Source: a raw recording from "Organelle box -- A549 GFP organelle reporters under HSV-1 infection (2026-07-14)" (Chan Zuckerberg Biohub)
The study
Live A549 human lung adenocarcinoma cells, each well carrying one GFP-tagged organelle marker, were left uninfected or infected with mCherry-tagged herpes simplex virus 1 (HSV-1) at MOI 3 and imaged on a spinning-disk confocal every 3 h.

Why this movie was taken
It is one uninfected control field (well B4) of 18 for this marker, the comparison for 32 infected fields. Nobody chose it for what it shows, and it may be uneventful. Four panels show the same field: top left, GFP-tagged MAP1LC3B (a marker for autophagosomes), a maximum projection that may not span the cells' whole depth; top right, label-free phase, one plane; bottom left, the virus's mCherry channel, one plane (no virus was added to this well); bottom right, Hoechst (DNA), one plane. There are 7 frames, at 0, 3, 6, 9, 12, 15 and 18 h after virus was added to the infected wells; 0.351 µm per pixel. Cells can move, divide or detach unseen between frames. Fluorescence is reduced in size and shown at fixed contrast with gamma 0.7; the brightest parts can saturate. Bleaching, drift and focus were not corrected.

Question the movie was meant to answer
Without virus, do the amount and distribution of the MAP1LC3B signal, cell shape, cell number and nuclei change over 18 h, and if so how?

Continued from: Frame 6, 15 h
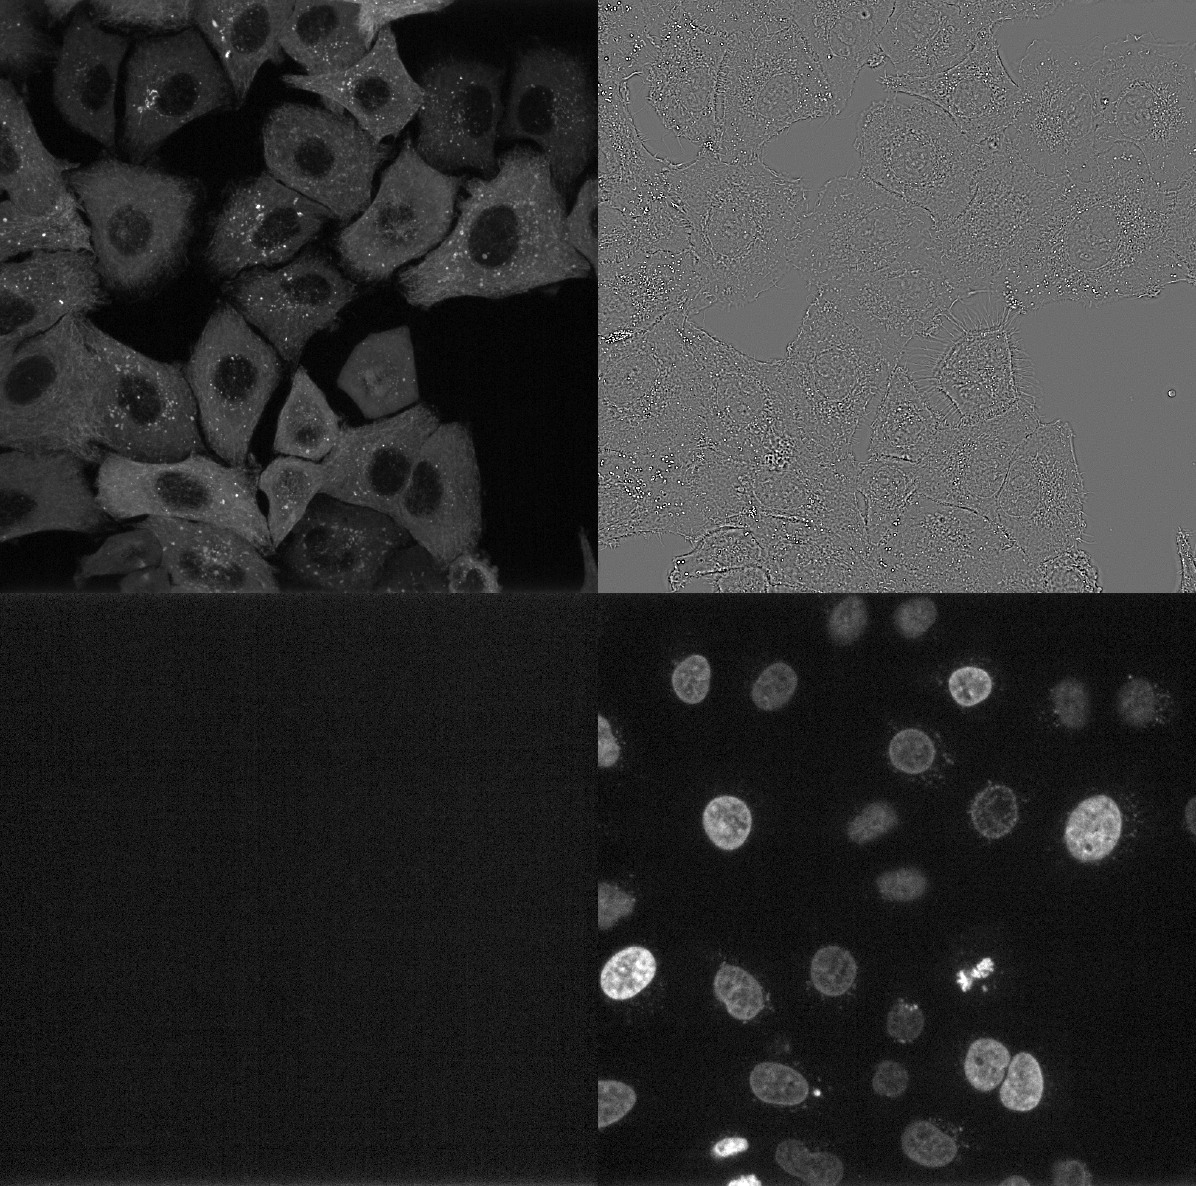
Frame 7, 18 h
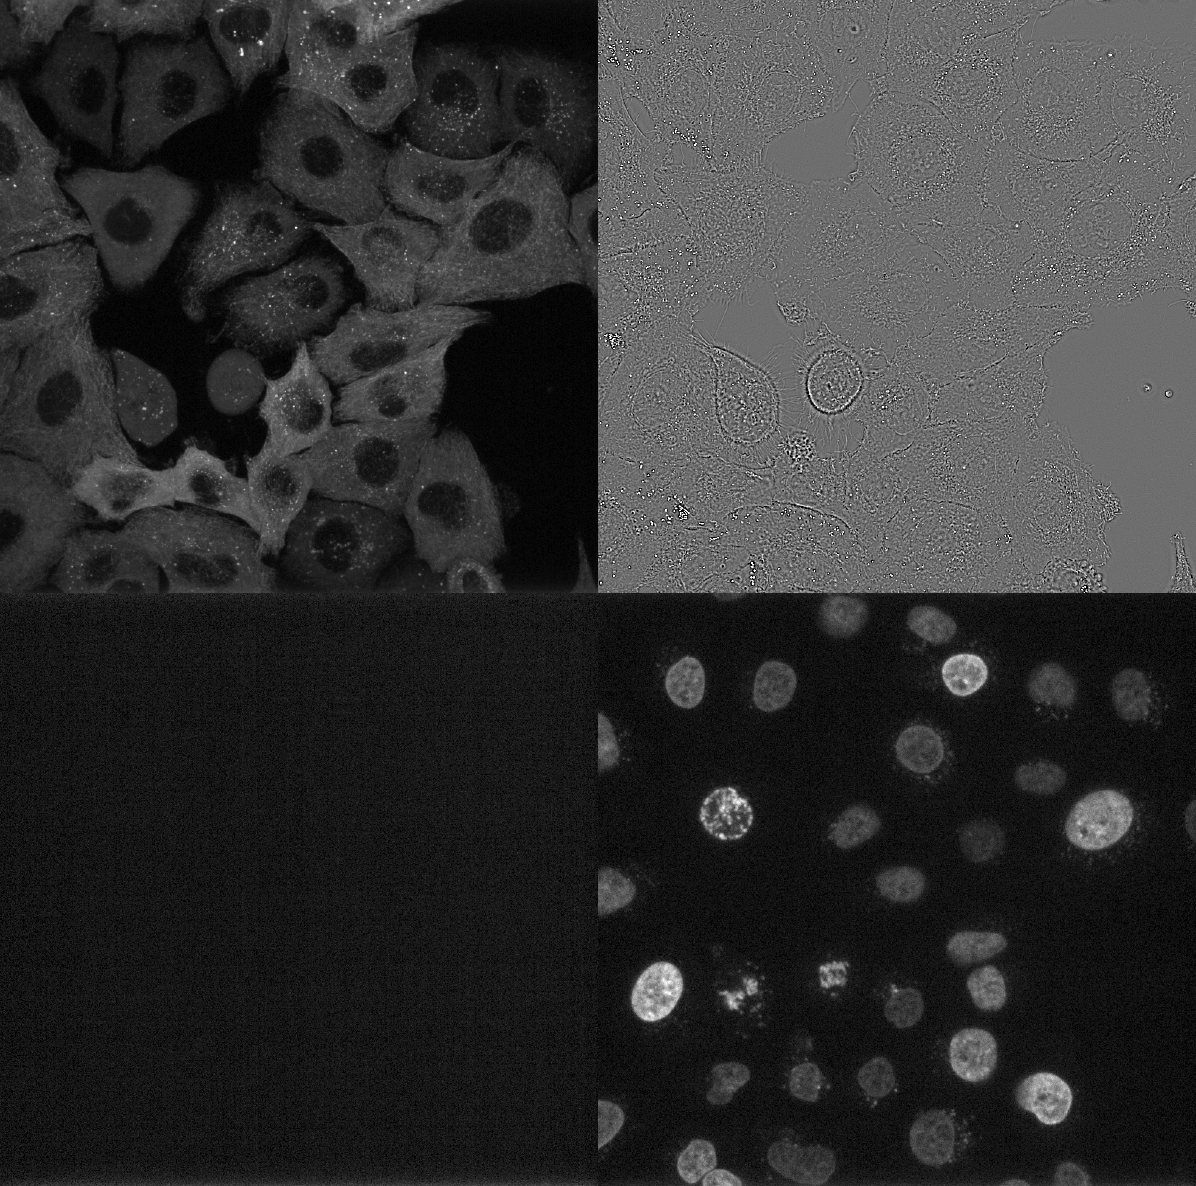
The uninfected cells are proliferating strongly. The 15 h prometaphase cell has become two respreading daughters, so it was not arrested, and the lower-left telophase pair has decondensed its nuclei. The cell in probable prophase left of the large bright nucleus has become a pair, as has the bright lower-left spindle cell. Three more have entered mitosis: the left triangular cell has thread-like chromatin but still excludes MAP1LC3B from its nucleus, fitting prophase; a teardrop cell has clumped, unaligned chromosomes; and its rounded neighbour is probably in metaphase or early anaphase. Scattered Hoechst specks around the clumped chromosomes are probably lysosomal dye, though stray chromosomes are possible.

MAP1LC3B fills the teardrop and rounded cells, supporting envelope breakdown. Puncta respond unequally: the rounded cell has lost most of its own, while the teardrop cell keeps roughly half, packed into a smaller outline. The prophase cell has already lost its filamentous MAP1LC3B, so this pool reorganizes before the envelope opens, probably as interphase microtubules are dismantled. The upper-left cluster has vanished while upper-right cells show more puncta, so changes remain local.

Over 18 h, visible nuclei rose from roughly two dozen to about 35, through division plus edge arrivals, and cell cover rose from about 46 to 79% of the field, without sustained field-wide LC3 accumulation or clear death. The clustered late mitoses may reflect recovery from plating or handling, or chance.

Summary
These uninfected A549 cells kept autophagy at a basal level while they migrated, spread and then proliferated. MAP1LC3B stayed mostly cytosolic, partly along filaments that are probably microtubules, with a variable minority in puncta, probably mainly autophagosomes. Puncta number reflects formation minus clearance, so it does not measure flux. At 0 h one lower-edge cell was in mitosis and an upper-left pair was probably finishing cytokinesis; by 3 h the edge cell had very probably divided. From 3 to 9 h, cells spread and changed direction without visible division, and single cells gained, lost or regrouped puncta; the central cell ringed its nucleus with them at 9 h. By 12 h that cell and a top-edge cell had very probably become pairs. At 15 h the lower-centre cell was in prometaphase or early metaphase, another was probably in prophase, a lower-left cell was in telophase, and two further pairs had appeared. By 18 h these had produced daughters, another spindle cell had become a pair, and three cells were in mitosis. The blebbed lower-edge cell persisted; I saw no clear death.

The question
The movie answers it partly. Visible nuclei rose from about 24 at 0 h to about 35 at 18 h, through division plus edge traffic. Cell cover rose from about 46 to 65% of the field by 9 h, mainly by spreading, and to 79% by 18 h. Many spindle-shaped cells became broader and polygonal, and cells entering mitosis retracted or rounded; interphase nuclei otherwise kept ordinary morphology. MAP1LC3B signal per cell area fell by about 30%, while its total over the field rose by about 17%. Thinning during spreading therefore explains much of the dimming; dilution by division and bleaching may add to it. Puncta per cell area fell by about 15 to 50% depending on the detection threshold, so there was no field-wide accumulation. MAP1LC3B distribution changed locally, around nuclei (9 h) and in mitosis (15 and 18 h). Hoechst brightness also varied with focus. One field at 3 h intervals gives neither flux nor well-to-well variation.

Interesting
1. Divisions came in two groups: one mitosis and one probable cytokinesis at the start, none evident from 3 to 9 h, then eleven divisions or mitotic entries. Cells may be recovering from plating or handling, but chance is possible: three other control fields each contain a mitosis or fresh pair by 9 h. I am moderately sure of the pattern here, unsure that it generalizes. Scoring all control fields and a FUCCI cell-cycle reporter would test it.

2. MAP1LC3B reorganized in mitosis, but its puncta did not behave uniformly. The filamentous pool gave way to a smooth one, already in prophase in the triangular cell (18 h). Puncta became few in the lower-centre cell (15 h) and the rounded cell (18 h), yet the teardrop cell kept many. In other cells initiation is repressed in mitosis while existing LC3 puncta can last about 30 min (PMC7138195), though active mitotic flux has also been reported (PMC5129964). I am confident of the smoothing, unsure about autophagy itself. Full-depth imaging every few minutes with an early marker such as WIPI2 would separate new formation from persistence.

3. The cell with the largest, brightest nucleus, right of centre, never divided; its nucleus is about twice the typical area. It may be polyploid, held in G2 or merely slow. I am unsure, since Hoechst saturated there at 0 h and also reports uptake and focus. Integrated DNA content from full-depth stacks, chromosome FISH and cyclin B1 staining would distinguish these.

